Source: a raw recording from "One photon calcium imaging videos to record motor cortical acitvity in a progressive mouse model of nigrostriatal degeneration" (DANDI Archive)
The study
MitoPark mice gradually lose their nigrostriatal dopamine neurons, a model of progressive parkinsonism. The authors imaged primary motor cortex (M1) repeatedly, at several ages, in MitoPark and control mice during a reach-to-grasp task.

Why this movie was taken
It is one of many recordings in that series, not chosen for what it shows, and may be uneventful. MitoPark mouse ncb2066, 14-week age point, freely moving; listed as layer 5 corticospinal neurons. Viral GCaMP6f (CaMKII; excitatory neurons) brightens as calcium rises when a neuron fires. Head-mounted one-photon microscope, side view through a prism lens. Left: fluorescence with out-of-focus glow; any blood vessels look dark. Right: same field, local dF/F minus its 25 px blur, zeroed at each pixel's 25th percentile, -0.3% (black) to +3.3% (white); field-wide changes are removed, and vessel edges can show with motion or width changes. Recorded at 20 Hz; 7 raw frames averaged per frame (about 0.35 s), so brief events are smoothed. Clip 0 to 59.45 s, an excerpt (raw frames 18955-20151 of 25443). No motion or bleaching correction; scale and reach times not given; orientation may be rotated or mirrored.

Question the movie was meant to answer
How does activity of M1 neurons during skilled reaching compare across ages and between MitoPark and control mice as striatal dopamine declines?

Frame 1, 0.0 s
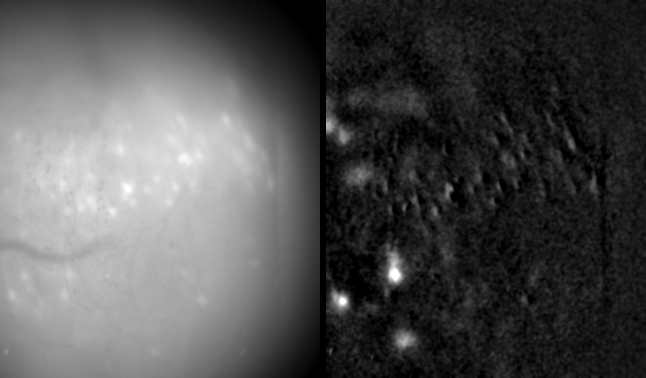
Primary motor cortex is seen from the side here, so excitatory pyramidal neurons and the dendrites they send toward the pia can share one field. These cells integrate thalamic, cortical and neuromodulatory input. Corticospinal neurons in layer 5 carry the result to the spinal cord, helping to shape reach and grasp. When a neuron fires, calcium enters through voltage-gated channels and GCaMP6f brightens, decaying over a few hundred milliseconds after a brief burst. In MitoPark mice, failing dopamine neurons should reach motor cortex mainly through basal ganglia-thalamic loops: in other mice lacking dopamine, thalamic drive to M1 pyramidal tract neurons weakens [PMC10446482]. Direct dopamine input to M1 comes largely from the ventral tegmental area [PMC4418826], and MitoPark mesolimbic dopamine fails later and less than nigrostriatal [PMC6940785], so its loss is less certain here.

At the start, activity is sparse. A densely labelled band of somata lies on one side of a dark blood vessel, with scattered cells on the other. Three of those scattered neurons are well above their own baselines, suggesting recent firing. One has a hazy extension pointing toward the dense band, probably its apical dendrite, which would make the scattered cells deeper and the band more superficial. I use deep and superficial in that sense, but the orientation is not given. Which group is layer 5 is open; if the band is, the scattered cells may be layer 6. Softer glows near the band may be out-of-focus cells or dendrites. Most band cells show paired bright and dark edges, which indicate slight tissue displacement rather than firing.

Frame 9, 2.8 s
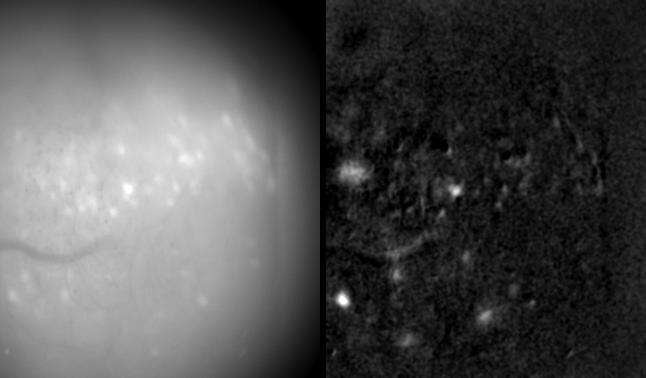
Activity passes from one small set of neurons to another rather than rising across the population. The deep neuron with the hazy extension loses about half its somatic calcium in 1.5 s and two thirds by 2.8 s, as expected when firing slows or stops and pumps clear the ion. The near part of its extension fades in step with it, which fits a dendrite of the same cell, though spread of the soma's own light could do the same.

Its neighbour across the deep group stays strongly active throughout. Its calcium climbs to a peak near 1.4 s, higher than the display can show, and has fallen by about a third at 2.8 s, so it is probably firing repeatedly and starting to slow. A band neuron emerges as a compact, lasting signal by 1.7 s, when displacement edges have nearly vanished, so it is probably truly active. Two more deep neurons brighten by 2.4 s, one clearly and one weakly.

Such staggered timing suggests cells receiving different inputs, but without reach times it cannot be tied to movement. At 2.8 s the vessel's edge and the band's edges reappear together, pointing to renewed tissue motion more than vessel dilation.

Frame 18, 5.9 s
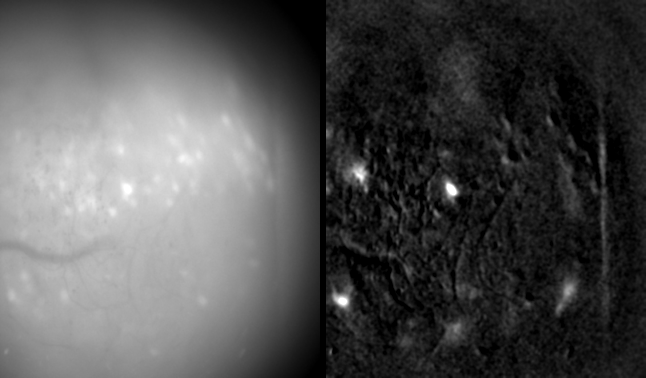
Three sources now carry sustained calcium while others take brief turns. The bright band neuron strengthens by 3.5 s and stays up for the rest of the interval. The persistently active deep cell never falls silent, but its calcium sags to little more than half its earlier peak by about 5 s and turns upward again at 5.9 s, so it is probably firing in successive bouts rather than steadily; the clipped display hides this. A soft source within the band, probably a cell out of focus, roughly doubles its signal between 2.8 and 4.5 s and stays up.

Around them, recruitment remains sparse and staggered. The deep neuron that brightened earlier fades by 3.5 s. A smaller deep neighbour peaks near 4.9 s and falls back as a softer deep signal emerges and persists. By 5.6 s another elongated deep cell rises, strengthening by 5.9 s. Its lack of a matching dark edge favours firing, and its shape may include a proximal dendrite. The haze between it and the band could be its apical dendrite, though this is a guess.

From 5.6 s, paired edges on vessels and band cells show the tissue shifting, probably as the animal moves. The timing overlaps with the new deep activity, but doesn't establish that it drives a reach.

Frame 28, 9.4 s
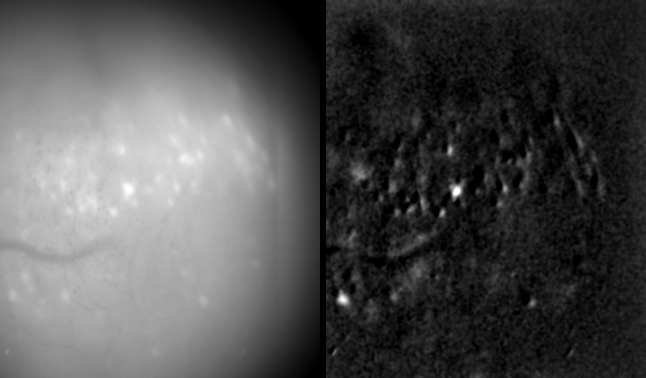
Several sources reach a shared maximum near 7 s and then wind down, with no comparable group replacing them. The elongated deep cell, the soft glow within the band and the persistent deep cell all peak between 6.6 and 7.3 s, which could mean shared input. Their peaks follow the tissue shift at 6.3-7.0 s, so a link with body movement is possible but unproven. The softer deep signal fades first, largely gone by 7.7 s. The elongated deep cell stays bright through 7.0 s, then loses most of its calcium by 8.7 s. Because it was still bright at 7.7 s, after the fine vessel edges had quieted, its signal was probably real firing. It takes over 1.5 s to halve, slower than expected after one brief burst, so its spikes may have tapered off, though calcium buffering could also slow it.

The blurred glow within the band, probably a cell out of focus, falls to about half its peak by 9.4 s. The persistent deep cell has lost more than half its calcium by then, and the persistent band neuron looks smaller too. Lower firing is likely, at least in the deep cell, where the fall remains once tissue shifts are allowed for.

The many band spots appearing from 8.4 s have adjacent dark edges, so they indicate movement rather than mass recruitment. A small deep neuron brightens near 8.4 s and then weakens, possibly after brief firing. Without behavioural timing, this quieting cannot be assigned to the end of a reach.

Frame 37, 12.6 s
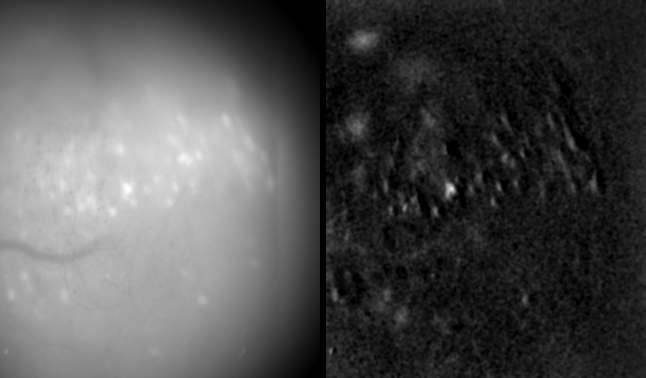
Activity is moving to a different set of sources: the persistent deep neuron winds down while new signals rise on the superficial side of the band. That deep cell is clearly dimmer at 10.5 s, after the displacement edges vanish, and is only weakly visible by 12.6 s. Its slow loss of calcium suggests firing tapered off. The persistent band neuron also weakens but stays active, so the earlier decline was not just displacement. The soft glow in the band lasts until about 11.2 s, then fades.

An elongated deep cell brightens by 11.2 s and weakens by 12.6 s. A faint strand between the bright band neuron and the deep side appears around 11.5 s, perhaps a dendrite, though its parent cell is unclear. Broad superficial glows build from about 11.2 s; their softness suggests out-of-focus cells or apical tufts.

The vessel's faint brightening near 11.5 s could reflect narrowing or a small shift. At 12.6 s, paired edges across the band indicate renewed movement, but the superficial glows began earlier, in quieter tissue.

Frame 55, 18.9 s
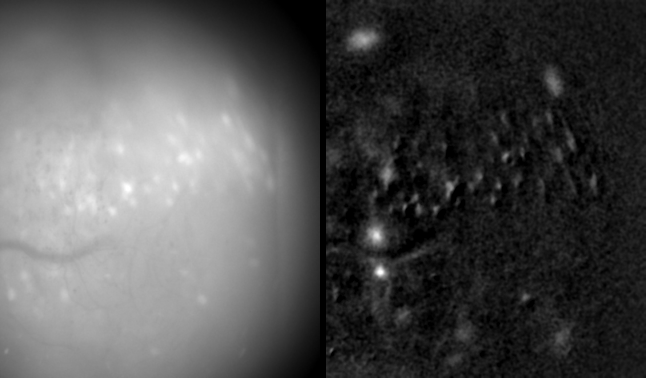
Activity passes between band neurons, then a pair of sources flanking the vessel fires again. The band cell that was active at 12.6 s is weak by 13.6 s, while a neighbour nearer the deep group brightens, peaks around 15.7 s and loses most of its calcium by 17.8 s. Several seconds of elevated calcium suggest a sustained train of spikes that tapers off. The glow on its superficial side outlasts it, so it is not simply that neuron's apical dendrite; an out-of-focus cell is also possible.

The vessel-flanking pair brightens at 13.6 s, fades, then returns more strongly at 18.9 s. Their repeated pairing suggests shared input, or soma and dendrite of one neuron crossing the vessel. Two superficial sources also strengthen by 18.9 s, one having faded since 13.6 s.

Paired edges show renewed tissue motion at 18.9 s, but the pair's earlier appearance in quieter tissue favours real activity. Whether these episodes accompany reaching remains unknown.

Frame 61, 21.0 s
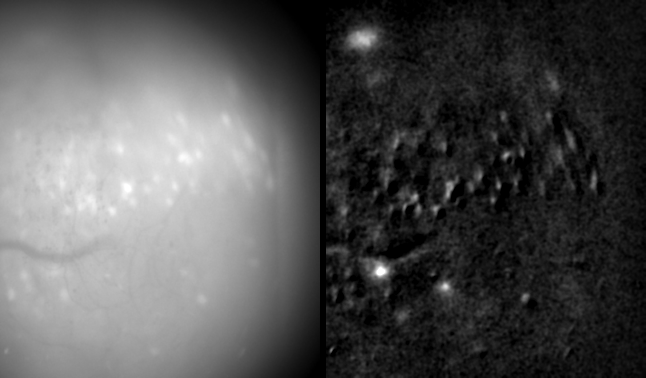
The pair flanking the vessel comes apart: the member on the deep side keeps strengthening to about 20.3 s and is still bright at 21.0 s, though already falling, while its band-side partner peaks at 19.2 s, loses calcium steadily and is nearly gone. The partner's decline starts by 19.6 s, in quiet tissue, so displacement alone does not explain it. The opposite trends weaken the earlier idea that they are soma and dendrite of one neuron and favour two cells with partly shared input, although compartments of one cell can differ.

A faint strand runs from the band-side source toward the superficial side around 19.6-20.3 s, probably its apical dendrite. A band neuron above it is active at 19.2-19.6 s and then fades, as do an elongated deep cell and one superficial source; the other superficial source persists. A new deep neuron appears at 20.6 s and is clear by 21.0 s, probably starting to fire. The band's paired edges at 21.0 s again signal motion, not recruitment.

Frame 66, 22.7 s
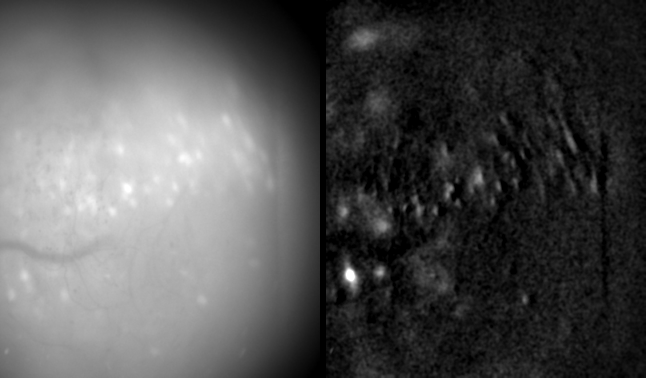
Activity is handed from one deep neuron to another on the same side of the vessel. The vessel-adjacent cell loses calcium steadily from 21.3 s as its firing tapers. The deep neuron that had just appeared peaks near 21.3 s and is nearly gone by 22.4 s, a short time course that fits a brief burst. A neighbouring deep cell emerges at 21.7 s, brightens sharply by 22.0 s and is still strong at 22.7 s, so it is probably firing repeatedly. Its elongated shape may include a proximal dendrite.

On the band side, one neuron rises at 21.3 s, peaks near 21.7 s and fades slowly. A softer source near the vessel builds from 22.0 s, and a diffuse deep glow follows, probably from out-of-focus cells or dendrites. A band neuron also strengthens at 22.7 s, while the persistent superficial source dims.

Displacement edges weaken as these signals grow, which favours neural activity over motion. The staggered turnover again shows sparse recruitment, with no known link to reaching.

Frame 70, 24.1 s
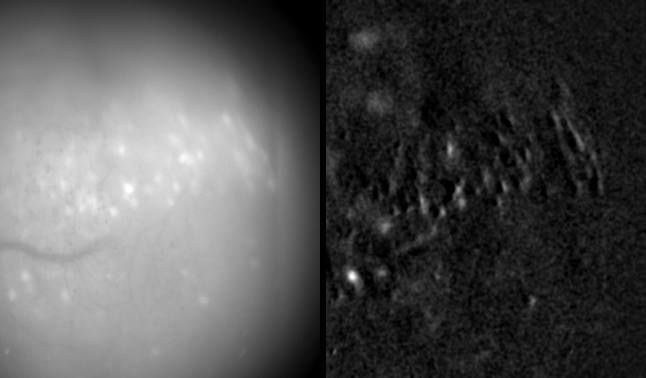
Activity winds down across both groups after a last climb in the leading deep neuron, and only one band cell clearly takes over. The strong elongated deep neuron raises its calcium further to a peak at 23.1 s, above the display's limit, and then falls steadily, losing nearly half by 24.1 s. It remains the most active cell, so its spiking has probably slowed or stopped with calcium still clearing. Its extension trails away from the band, which would suit a basal dendrite better than an apical one, although a second cell could overlap it.

The soft band-side source near the vessel fades gradually, and the diffuse deep glow is nearly gone by 23.8 s. Two band neurons are clearly active at 23.1 s but much weaker by 23.8 s, while a compact neighbour nearer the deep side emerges. One superficial source also dims after 23.4 s.

Paired edges vanish at 23.1 and 23.8 s but return at 23.4 and 24.1 s, suggesting repeated tissue shifts, perhaps from repeated body movement. The strand near the vessel's end at 24.1 s is therefore probably a displaced vessel edge, not an active dendrite.

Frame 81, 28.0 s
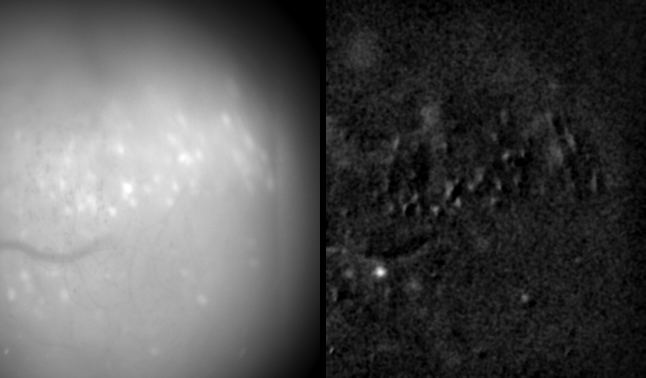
Deep-layer activity rebounds briefly, so the winding down at 24.1 s was a lull, and then narrows to one dominant neuron. By 24.8 s several deep cells have raised their calcium together while the tissue is quiet, which suggests real firing and perhaps a shared input. The formerly strongest deep neuron fades over the next few seconds as its weakly active neighbour brightens. This neighbour is the deep-side member of the vessel-flanking pair that led near 20 s, now firing a second bout. It peaks at 25.9 s and then declines, though the clipped display makes it look steady: nearly half its calcium is gone by 27.3 s and about half by 28.0 s. Its fall is slow enough to suggest spiking that thins out rather than stops at once. Its old band-side partner barely rises this time, which strengthens the case that they are two neurons. The opposite trends in adjacent deep cells fit different inputs, but do not show that one inhibits the other.

Two soft band-side sources near the vessel fade by 26.6 s, and the superficial glow dims by 28.0 s. A band neuron brightens at 25.9 s and remains visible in quieter tissue at 26.6 s, so it is probably active. The vessel's brightening at 26.6 s and darkening at 28.0 s could reflect a width change or displacement; band edges at 28.0 s favour motion.

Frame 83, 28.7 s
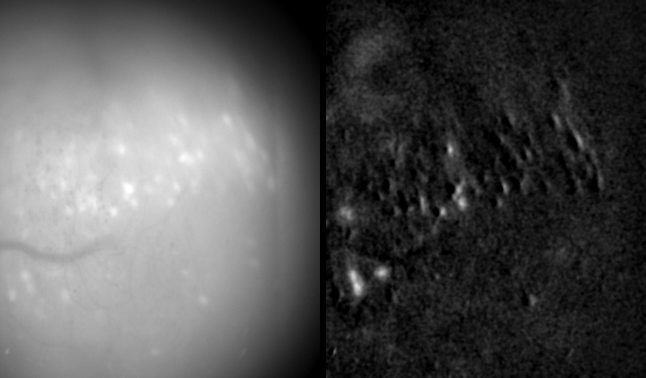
Deep-layer activity widens again as an elongated source joins the neuron that dominated at 28.0 s. This source, beside the dominant cell, first rises as two faint lobes at 28.3 s and becomes one of the two strongest deep signals by 28.7 s. Such a fast rise fits a burst of spikes opening voltage-gated calcium channels. Its lobe nearer the vessel lies where the neuron that led at 22.7-24.1 s fired, so that cell has probably become active again. The far lobe is now slightly brighter than the near one, whereas only the near one stood out at 23.1 s. That change favours two overlapping cells firing together over one soma with its proximal dendrite, though it does not exclude the latter. The dominant neighbour stays active but looks dimmer by 28.7 s, so its firing may still be slowing. A soft source across the vessel also strengthens over the interval, perhaps through shared input.

The band's paired edges reverse polarity between 28.3 and 28.7 s, so the tissue has shifted back the other way, probably with body movement. The deep source grows through that reversal without a matching dark edge, which favours real firing. The brighter band spots cannot be separated from displacement, and no link to a reach can be made.

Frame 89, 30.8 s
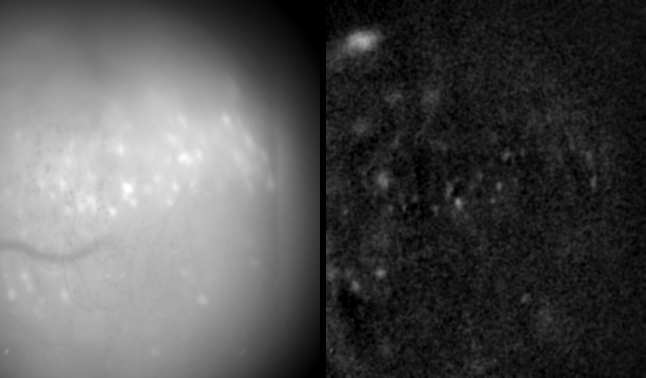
Activity shifts from the deep group to the superficial side as the deep burst ends. The elongated deep source loses most of its calcium by 29.4 s, a decay that fits a brief burst followed by calcium clearance. Its compact neighbour declines more slowly and is still weakly visible at 30.8 s, so its firing has probably tapered. The soft source across the vessel fades over the same second, consistent with shared input ending.

A broad source far on the superficial side builds from 29.4 s and is the strongest signal by 30.4-30.8 s. Its gradual rise suggests continuing spikes or dendritic calcium entry. Its blur could come from an out-of-focus cell or an apical tuft, but no connecting dendrite identifies a parent. A second superficial source peaks near 29.7 s and fades, while a band source appears at 30.4 s and persists.

The band's paired edges largely vanish by 30.4 s as the tissue settles, so these later signals are probably neural. Any relation to reaching remains unknown.

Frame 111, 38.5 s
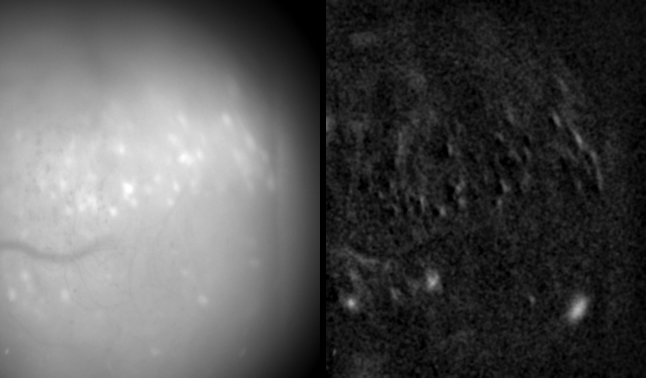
Activity moves back from the superficial side to the deep group, again through a changing set of cells. The far superficial source stays bright through 33.2 s, then loses calcium over several seconds to a trace by 38.5 s, suggesting prolonged input that tapers off. A band neuron peaks near 33.2 s, in fairly quiet tissue, so it is probably firing; a softer source between it and the deep group has already begun to fade.

By 34.6 s several deep sources are active, one with a faint strand toward the vessel, possibly an apical dendrite. They give way to a two-lobed source at 36.0 s, then to a cell beside the vessel at 37.1 s. A distant deep source emerges then and dominates by 38.5 s. It has no distinct soma in the raw fluorescence, which fits a cell dim at rest or out of focus.

Paired band edges from 36.0 s indicate motion, and the vessel's brightening at 37.1 s could be displacement or narrowing.

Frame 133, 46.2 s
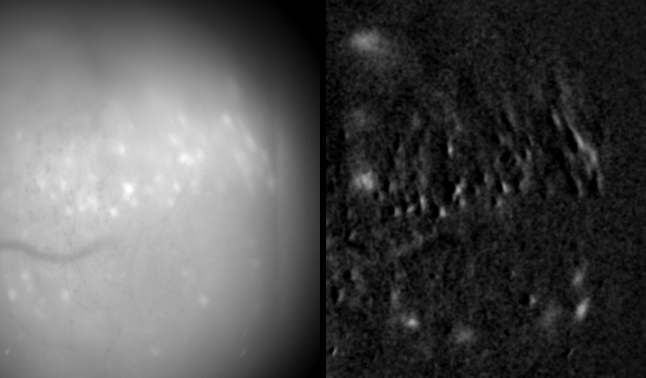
Activity narrows to a single dominant band neuron, then widens again across superficial, band and deep sources. The distant deep source loses much of its calcium by 39.9 s and fades further by 42.3 s, so its firing has probably tapered off. Once the tissue settles at 40.9 s, the band neuron stands out and stays bright through 42.3 s before weakening at 43.7 s. This outlasts a single brief burst, so it probably kept firing. A short extension toward the superficial side at 40.9 s is probably its proximal apical dendrite. A softer source on its deep side appears at 42.3 s and then fades.

Paired edges return at 44.8 s without an obvious rise in deep activity, showing that tissue motion alone need not accompany recruitment. By 46.2 s the far superficial source has returned, joined by a broad band source and several deep ones, including the distant site. The broad sources lack matching dark edges, favouring real calcium entry, perhaps from shared input; the narrow distant signals could be partly displacement.

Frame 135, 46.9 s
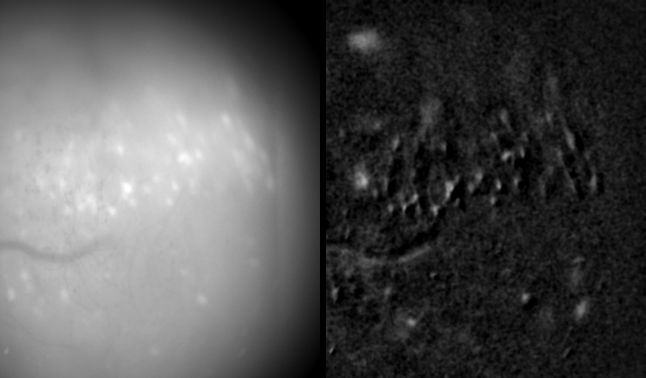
The same small set of neurons stays active, and a brief still moment separates their calcium signals from tissue movement. At 46.5 s the band's paired edges almost disappear, yet the far superficial source, the broad band source, one deep cell and both members of the distant pair remain bright. This supports real calcium entry at the distant site and weakens the earlier suggestion that those signals were partly displacement.

The deep side is already starting to quiet. A soft deep source dims by 46.5 s, and by 46.9 s the deep cell and both distant sources have weakened, the upper of the pair most. Firing is probably tapering, though renewed motion makes the final dimming less certain. A diffuse glow on the superficial side of the band appears faintly at 46.5 s and grows by 46.9 s, perhaps from dendrites or out-of-focus cells.

At 46.9 s the vessel has one dark and one bright margin, which fits a sideways shift better than dilation, so the reappearing band spots are not evidence of mass recruitment.

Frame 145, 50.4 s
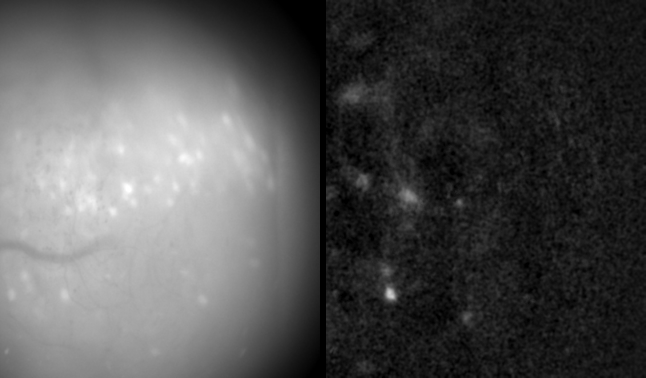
Activity changes hands within the band, then returns to the deep group as older sources fall silent. The tissue is nearly still by 47.9 s, when the broad band source reaches its peak. It then loses calcium slowly and is weak by 50.4 s, so a sustained train of spikes has probably tapered off. The far superficial source fades to a trace, and the distant pair is gone by 49.3 s, which confirms that the earlier deep dimming was more than motion.

A compact band neuron rises sharply by 48.6 s with a short superficial extension, probably its proximal apical dendrite, then declines. It is the same cell that led near 33 and 42 s. A softer source on its deep side rises and fades with it, as it did in both earlier bouts. The band neuron has also fired without it, near 16 and 23 s, so two cells with partly shared input are more likely than one neuron and its process, though neither is proved.

By 50.4 s a deep neuron with a distinct soma in the raw fluorescence has brightened from a weak signal at 49.7 s, suggesting a fresh burst. A new band source and a superficial glow appear too. Faint haze runs between them, possibly an apical dendrite, but its parent cell is unclear.

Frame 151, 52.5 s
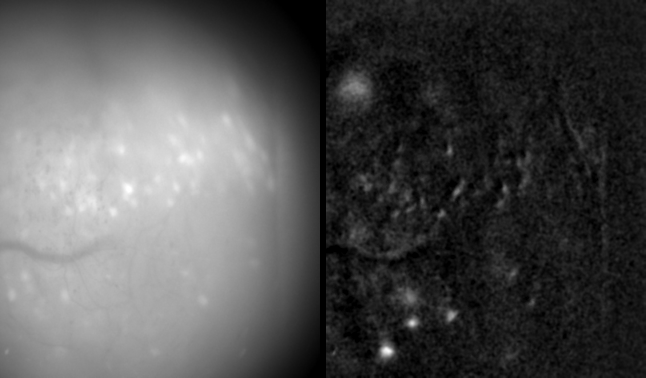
Deep-layer activity passes from cells near the vessel to a set farther from the band. The deep neuron that was bright at 50.4 s loses most of its calcium by 51.1 s, which supports a brief burst, though tissue motion may exaggerate the drop. Its neighbour nearer the vessel peaks around 50.7 s and fades by 51.8 s.

A soft deep glow and a compact source beside it are clear by 51.4 s and persist. A more distant source appears at 51.8 s and becomes the strongest by 52.5 s, while another joins at 52.1 s. These compact sources have no distinct somata in the raw fluorescence, so displacement of bright cell bodies is an unlikely cause; cells dim at rest are probably firing. The staggered onsets could reflect shared excitation reaching cells at different times, but do not show that they connect.

The superficial glow persists as the band source fades, weakening the idea that they are one neuron. Paired band and vessel edges indicate renewed movement, not mass recruitment.

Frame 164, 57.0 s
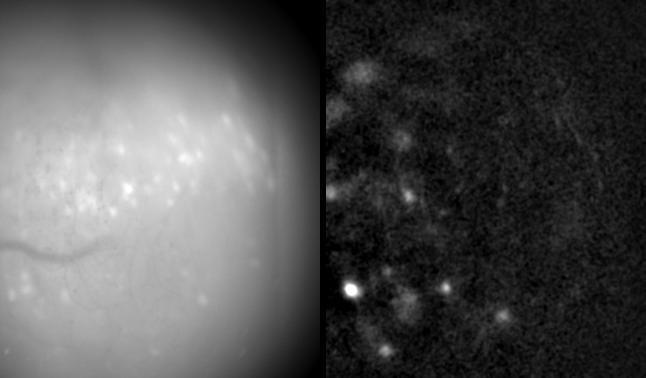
Deep-layer activity concentrates in one strongly firing neuron, then spreads again to several scattered cells. That neuron is faint at 53.2 s, clear by 53.9 s and dominant from 55.6 to 57.0 s. Its soma also brightens in the raw fluorescence. Its calcium rises in two steps, pausing around the strongest tissue shift at 54.6 s and then nearly doubling by 55.6 s to a plateau. That plateau outlasts the shift, so it is probably a sustained train of spikes. Of the two compact deep sources recruited earlier, one is nearly gone by 54.6 s and the other is down to half but lingers to about 56 s, while the soft deep glow beside them persists.

The distant source dims from 52.8 s to less than half by 54.2 s, before the strongest shift, and is back to full strength by 55.3 s. A soft deep source nearer the vessel hardly changes meanwhile, so two rounds of firing explain this better than loss of focus. The superficial glow fades and is replaced by a second glow beside it, so the recovery there is probably a different source. Another superficial source nearer the band joins at 55.6 s and then weakens.

By 57.0 s the displacement edges have nearly vanished, yet a compact band neuron, softer superficial-side sources and two more deep sources are newly bright. Such onsets in quiet tissue favour real firing, with shared input one possibility; no link to a reach can be made.

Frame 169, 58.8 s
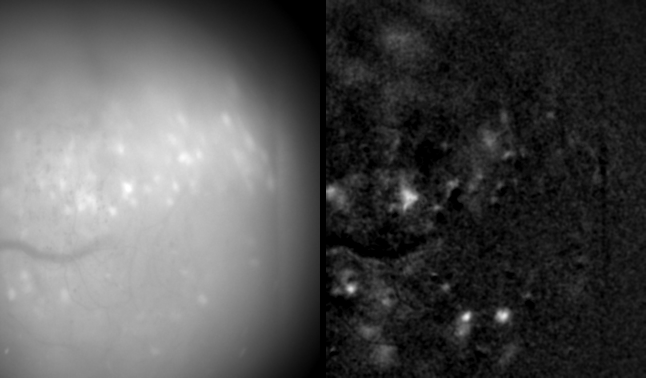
Deep-layer activity is handed from the neuron that dominated at 57.0 s to two cells farther from the vessel. The old leader loses most of its calcium over about 1.5 s, a steady decline that fits a spike train tapering off, and a small deep neighbour fades with it. One of the new cells, already weakly active, climbs to a peak by about 57.7 s. Its partner is absent at 57.4 s, faint at 57.7 s and bright by 58.1 s, a fast rise that fits a burst. Both stay high, so they may share input, though their onsets differ. Neither has a distinct resting soma and both rise before the strongest motion, favouring real firing.

Another band neuron and a soft source near the vessel are active only briefly, around 57.4-57.7 s. The later band brightening comes with paired edges, so firing and displacement are mixed there. The vessel darkens with a bright deep margin, as a shift of the tissue toward the band would produce; its width shows no clear change.

